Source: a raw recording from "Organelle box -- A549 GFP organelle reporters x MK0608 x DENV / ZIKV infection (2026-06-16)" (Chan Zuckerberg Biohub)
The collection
Live A549 human lung adenocarcinoma cells carrying one GFP organelle marker and one mCherry virus sensor were filmed with or without dengue or Zika virus, and with the antiviral MK-0608 (an inhibitor of viral genome replication) or its solvent DMSO, so that organelles and infection can be compared across conditions.

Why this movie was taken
It is one of 16 fields of Zika virus with 30 µM MK-0608 (well D4); fields of one well may overlap. Comparison wells are Zika with DMSO, and uninfected with either treatment. Top left: GFP-SEC61B (endoplasmic reticulum), a maximum projection that may miss part of the cell depth. Top right: label-free phase, one plane. Bottom left: mCherry pAL17, a Zika translocation sensor; from general knowledge, such sensors sit in the endoplasmic reticulum and enter the nucleus once cut by the viral protease. Bottom right: merge, GFP green, mCherry magenta. Four frames at 0, 6, 12 and 18 h after the first; filming began a few hours after virus addition, dose not given. Scale 0.353 µm per pixel; fixed contrast, gamma 0.7, bright parts can saturate; no bleaching, drift or focus correction. Cells can move, divide or detach unseen between frames.

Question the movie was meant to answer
In cells given Zika virus and MK-0608, do the distribution of the sensor, the endoplasmic reticulum or the cells themselves change over 18 h, and if so, how?

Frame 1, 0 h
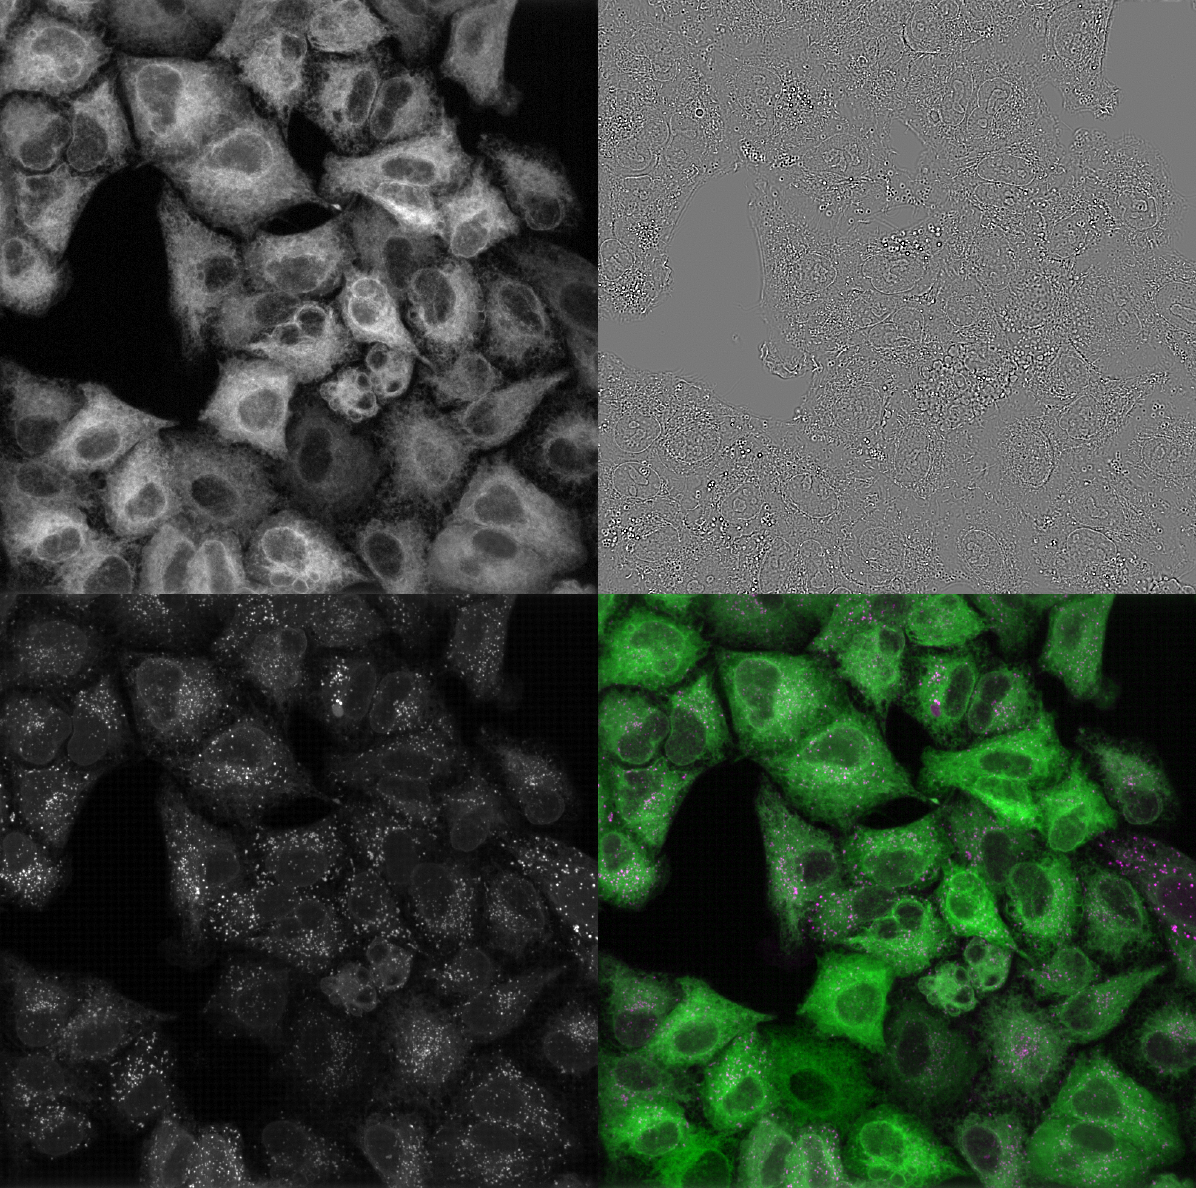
These A549 lung carcinoma cells combine the membrane Zika virus needs with a reporter of its protease. SEC61B belongs to the translocon, where proteins enter the endoplasmic reticulum (ER), so it outlines the ER network and nuclear envelope. In general, flaviviruses translate their polyprotein at this membrane, the NS2B-NS3 protease helps cut it, and replication remodels the ER into vesicle-filled, often perinuclear compartments. Cleavage of the ER-held sensor should send mCherry into the nucleus. MK-0608, a nucleoside analogue, should block RNA synthesis by the viral polymerase but not translation of incoming genomes, so the test is whether protease activity ever builds up.

A few hours after virus addition, most cells are spread and attached, with reticular ER thinning toward the periphery and clear nuclear rims. The sensor marks a faint ER and nuclear-rim pool plus many cytoplasmic puncta, probably lysosomes or aggregates holding mCherry. Most nuclei remain dim, so there is no clear widespread cleavage, though early infection would look the same. One sensor-rich, SEC61B-poor cell at the field's edge has a faintly mCherry-positive nucleus, which its high expression could explain. A few central cells have SEC61B-outlined lobed or multiple compartments, perhaps fragmented nuclei or vacuoles; without a DNA marker or uninfected control, these cannot be attributed to virus.

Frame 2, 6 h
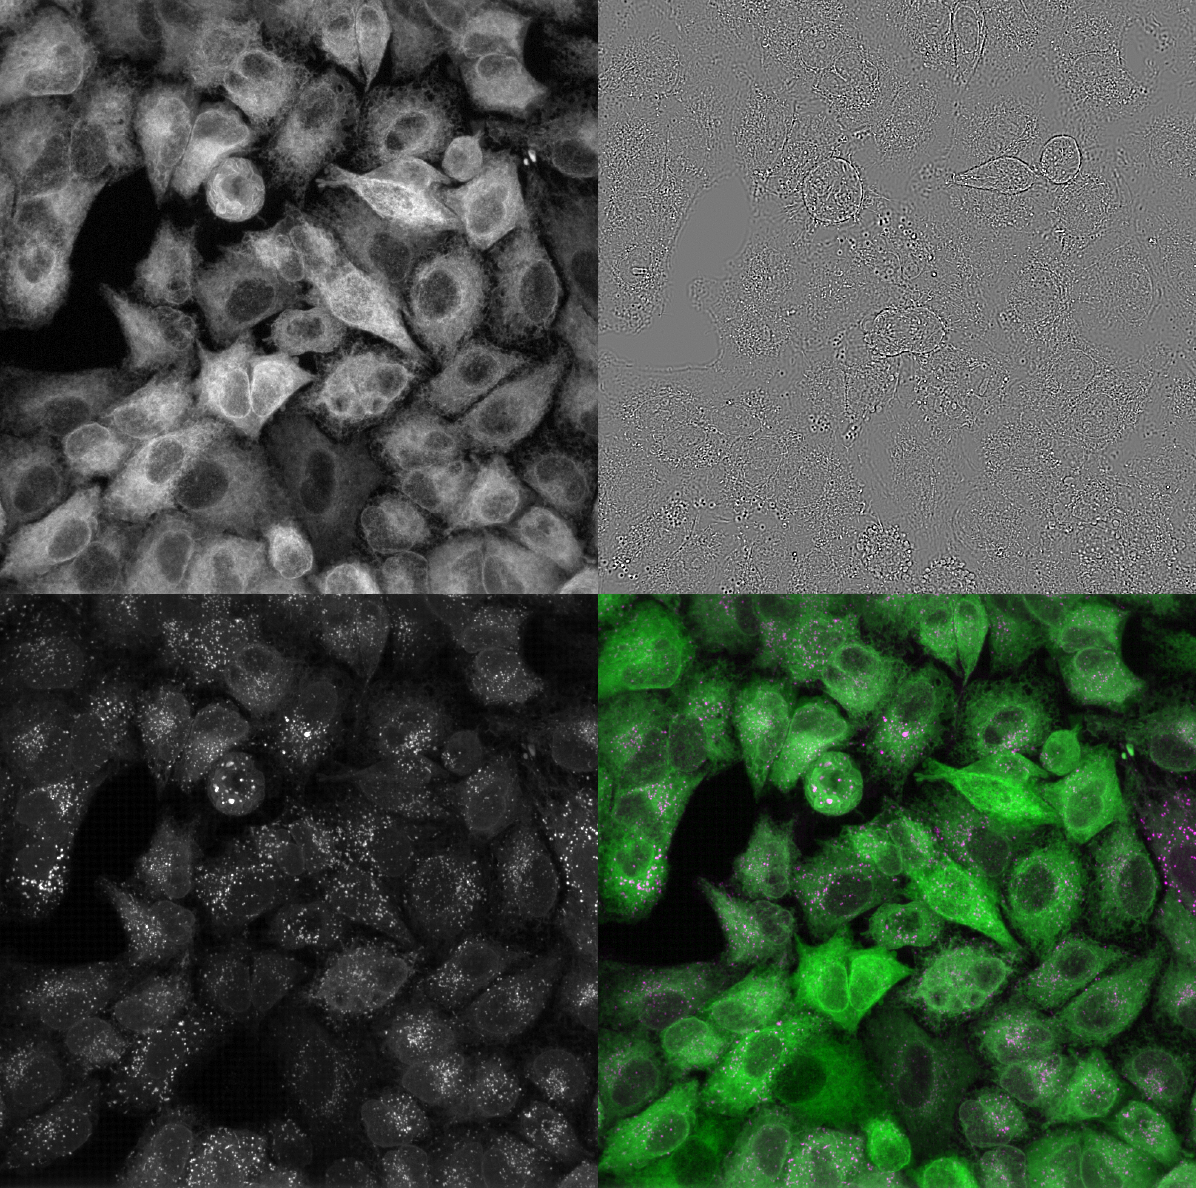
The culture keeps growing while the sensor stays in its uncut pattern, so protease activity has not visibly built up. Cells have moved into much of the cell-free space, and the sheet looks more crowded. A strongly SEC61B-positive cell near the centre is now replaced by two abutting cells of similar brightness, probably its daughters. One rounded cell, sharply outlined in phase, has its ER pushed outward around a cleared centre, with sensor puncta displaced around it; this fits mitosis, but rounding before death is not excluded. A smaller round cell is equally ambiguous.

Most nuclei remain dim in mCherry, with the sensor still in puncta and a faint ER and nuclear-rim pool. No common perinuclear ER clumping appears. This fits MK-0608 holding replication down, but also few infected cells or infection still too early.

The cell with multiple compartments, if the same one, has flattened and spread, arguing against apoptotic fragmentation; micronuclei or vacuoles remain possible.

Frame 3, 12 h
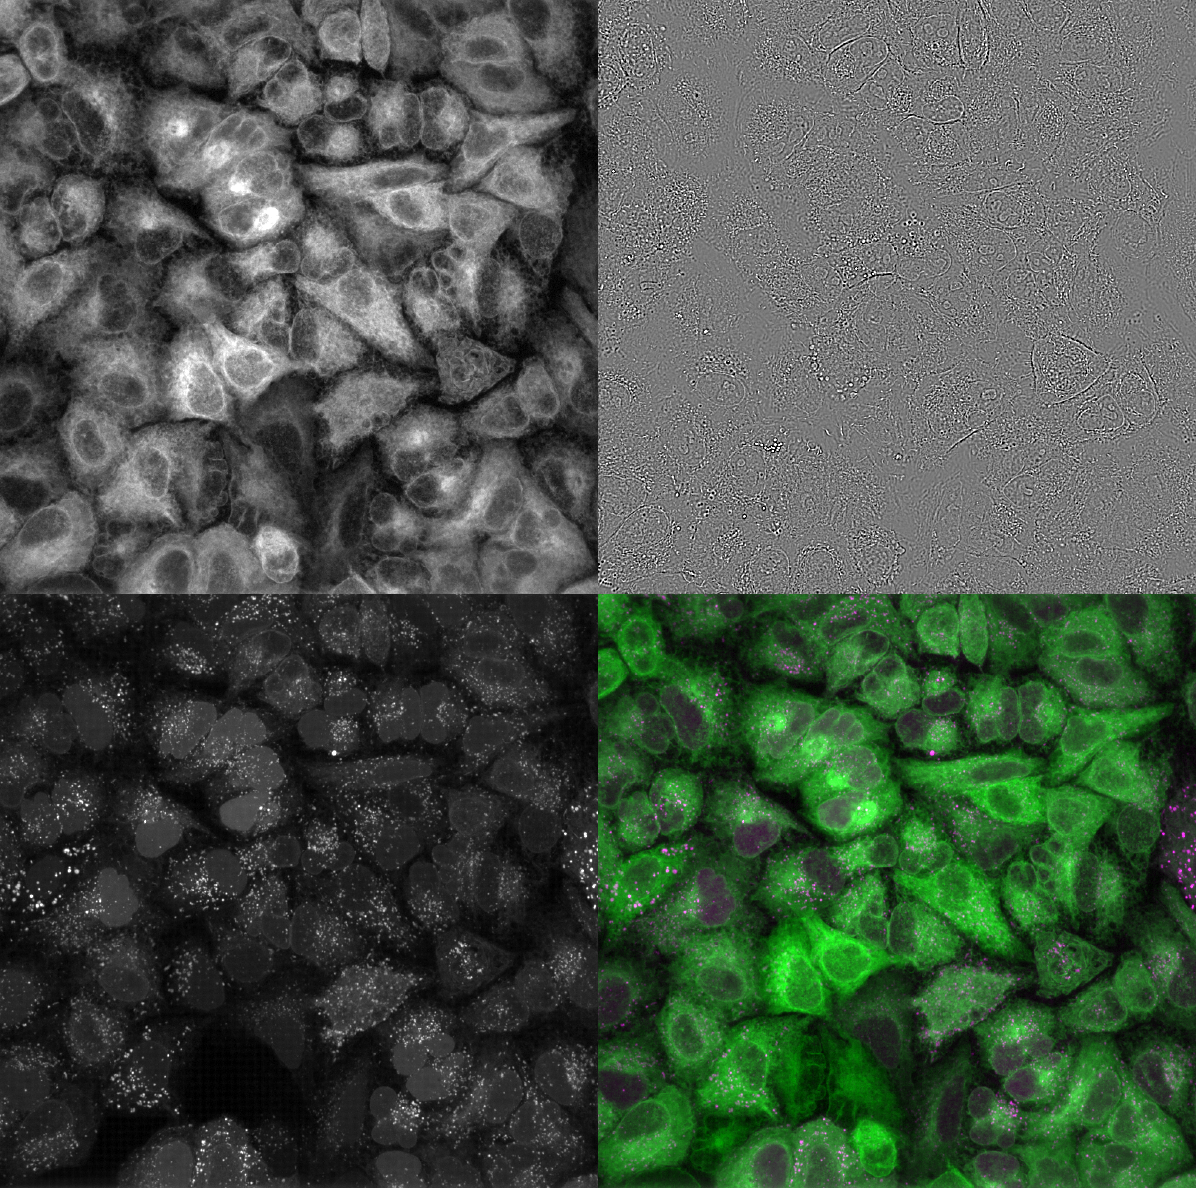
Viral protease activity has now become visible, though in a minority of cells: between 6 and 12 h mCherry went from being dim in most nuclei to filling some of them evenly, as expected when the sensor is cut from the ER. Uninfected wells show no such shift. In several cells the ER has also reorganised. SEC61B gathers into a dense mass beside the nucleus, most strikingly in a cluster of four crowded nuclei. At 6 h this place held two cells beside the rounded one, which is gone, so the cluster probably includes its daughters, packed tightly, though fusion is not excluded. In Zika-infected A549 cells, replication vesicles and modified ER gather at one side of the nucleus (PMC13288479), so these masses are probably viral factories, though SEC61B alone cannot prove it. Lobed nuclei are weaker evidence, since uninfected cells here have them too.

The dim nuclei at 6 h therefore mostly reflected early infection. MK-0608 has not prevented protease build-up, but it has probably slowed it: in two Zika-DMSO fields about twice as many nuclei are distinctly filled at this time, and ER masses are more widespread. The response is uneven: the bright daughter pair still has dim nuclei and no compact ER mass. Cells have meanwhile closed most of the gap, without obvious widespread death.

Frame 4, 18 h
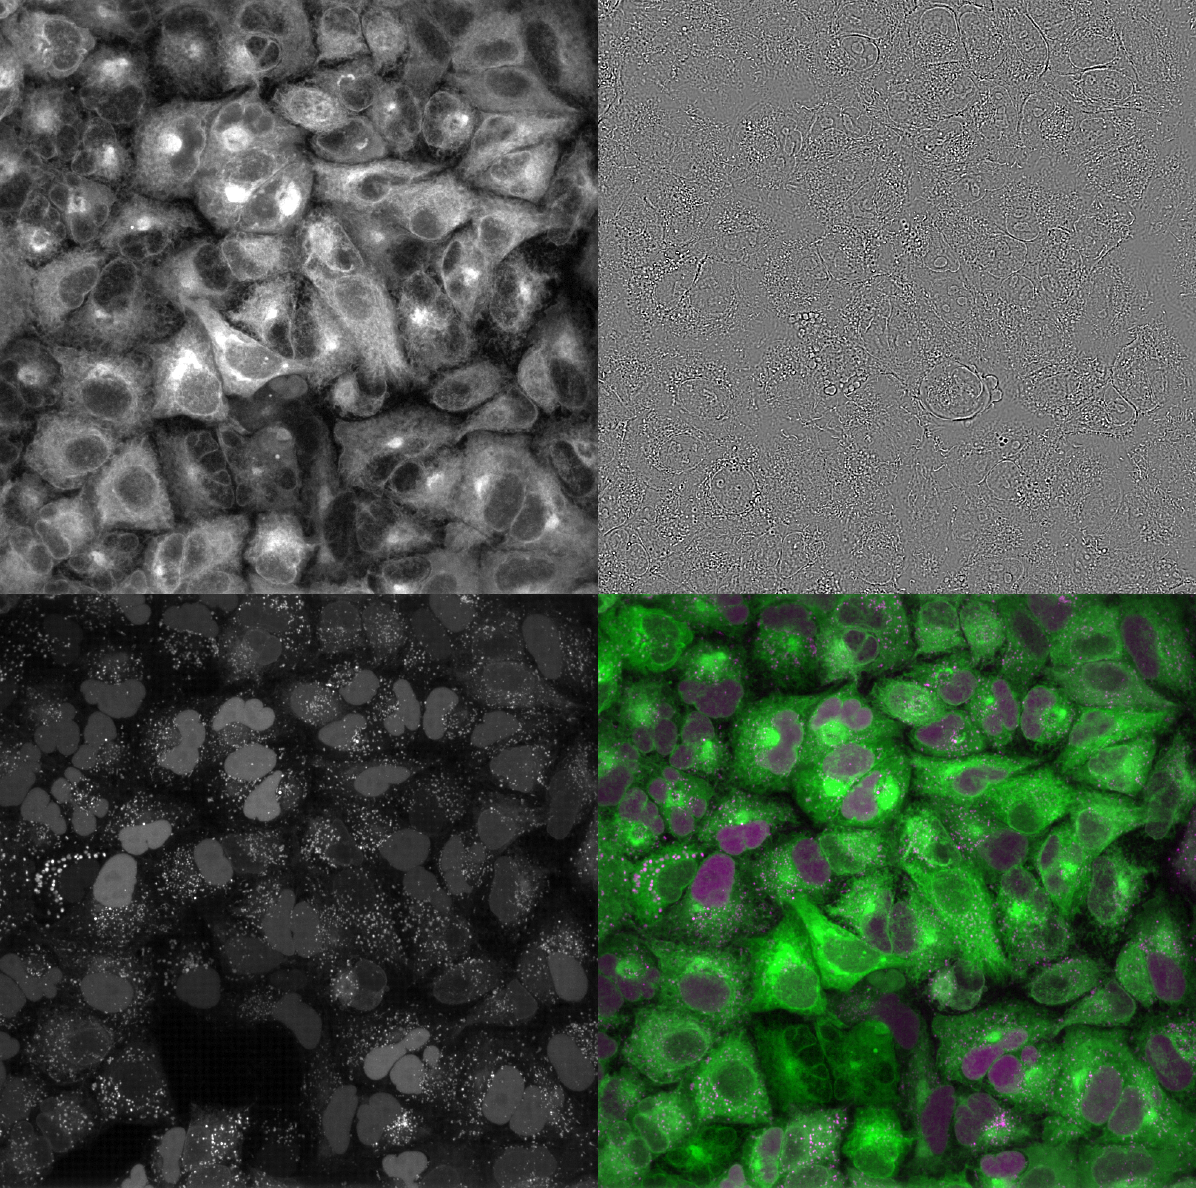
Cleaved sensor keeps accumulating and the ER continues to reorganise, so infection is advancing despite MK-0608. About twice as many nuclei are distinctly filled with mCherry as at 12 h, and the brightest are markedly brighter. Because mCherry adds up in the nucleus, this reports total cleavage rather than protease rate. SEC61B has condensed into compact masses beside the nucleus in roughly three times as many places, with nuclei bent into kidney or lobed shapes around them, most clearly in the crowded cluster. Growing replication compartments probably gather ER there and press on the nucleus. Uninfected wells show neither the filled nuclei nor such masses building up. Some replication has probably escaped the drug, since translation of incoming genomes alone would hardly sustain this. Zika-DMSO fields had reached a similar number of filled nuclei by 12 h and have brighter ones now, so MK-0608 probably delays infection by several hours.

In one cell, mCherry fills several separate SEC61B-outlined compartments, supporting a lobed or fragmented nucleus rather than vacuoles there.

The response stays uneven but is spreading. Both nuclei of the bright daughter pair now hold modest, even mCherry above their surrounding cytoplasm, and the ER beside at least one has thickened. Other cells keep dim nuclei and ordinary ER, including one rich in sensor puncta. A few SEC61B-positive cells lack detectable sensor, so cleavage cannot be read in them. One cell has rounded up with surface blebs around an intact-looking nucleus, suggesting early death, but most remain attached.

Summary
Zika virus makes its proteins at the ER, where its protease can cut an ER-held sensor and release mCherry into the nucleus, as shown for a similar reporter (PMC5850402). SEC61B marks that ER; MK-0608 should limit viral RNA synthesis. At 0 h, most of these A549 cells had reticular ER and dim nuclei, with the sensor in puncta and a faint ER pool. By 6 h, the cells had moved into free space and probably divided, but nuclei stayed mostly dim. By 12 h, mCherry filled a minority of nuclei and SEC61B had gathered into dense juxtanuclear masses in several cells. By 18 h, about twice as many nuclei were distinctly filled, many were brighter, and ER masses and nuclei bent around them were common. The masses are probably viral replication sites, as known from other Zika-infected A549 cells (PMC13288479). Protease activity thus built up despite the drug, though unevenly and later than without it. Most cells stayed attached; one blebbing cell was probably dying.

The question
Yes, all three change. The sensor moves from its ER and punctate pattern into a minority of nuclei between 6 and 12 h and into many by 18 h, although puncta persist. The ER shifts from an even network to compact juxtanuclear masses, in several cells at 12 h and many at 18 h, with indented nuclei. The culture becomes more crowded, with cell-free area falling from about 18% to 2%, without widespread visible loss. Uninfected fields, with or without drug, also fill in and contain some lobed nuclei, but their sensor stays out of nuclei and compact ER masses do not increase. Sensor release and ER condensation are therefore virus-linked; crowding and nuclear lobing alone are not. In two Zika-DMSO fields about twice as many nuclei are filled at 12 h and the brightest are brighter at 18 h. A second drug-treated field lags in the same way. So 30 µM MK-0608 probably delayed infection by several hours without stopping it, in line with partial inhibition at a similar dose in Vero cells (PMC4862633). One well per condition leaves the size of the delay uncertain.

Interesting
First, sensor cleavage and ER condensation do not always match at 18 h: some of the brightest nuclei sit beside only modest SEC61B masses. Protease output and ER remodelling may follow different clocks, or sensor levels may differ. ER masses need not prove genome replication, since expressed Zika non-structural proteins can gather ER by themselves (PMC10754076). Moderately sure; test with frequent imaging, normalised sensor and double-stranded RNA staining.

Second, some cells lacking detectable sensor have lobed nuclear outlines and small juxtanuclear SEC61B foci at 18 h. Sensor-free cells in a Zika-DMSO field form clear, compact ER masses by 12 h, so this remodelling probably does not require the sensor. Moderate confidence; stain for viral NS3 and DNA.

Third, the probable daughter pair lags: its nuclei are dim at 12 h and only modestly filled at 18 h, far below the brightest cells, while a few other cells remain uncleaved. Later infection, an interferon response, a better drug response or little sensor could each explain this. Sure of the lag, unsure of the cause; test with lineage tracking, viral RNA FISH and an interferon reporter.

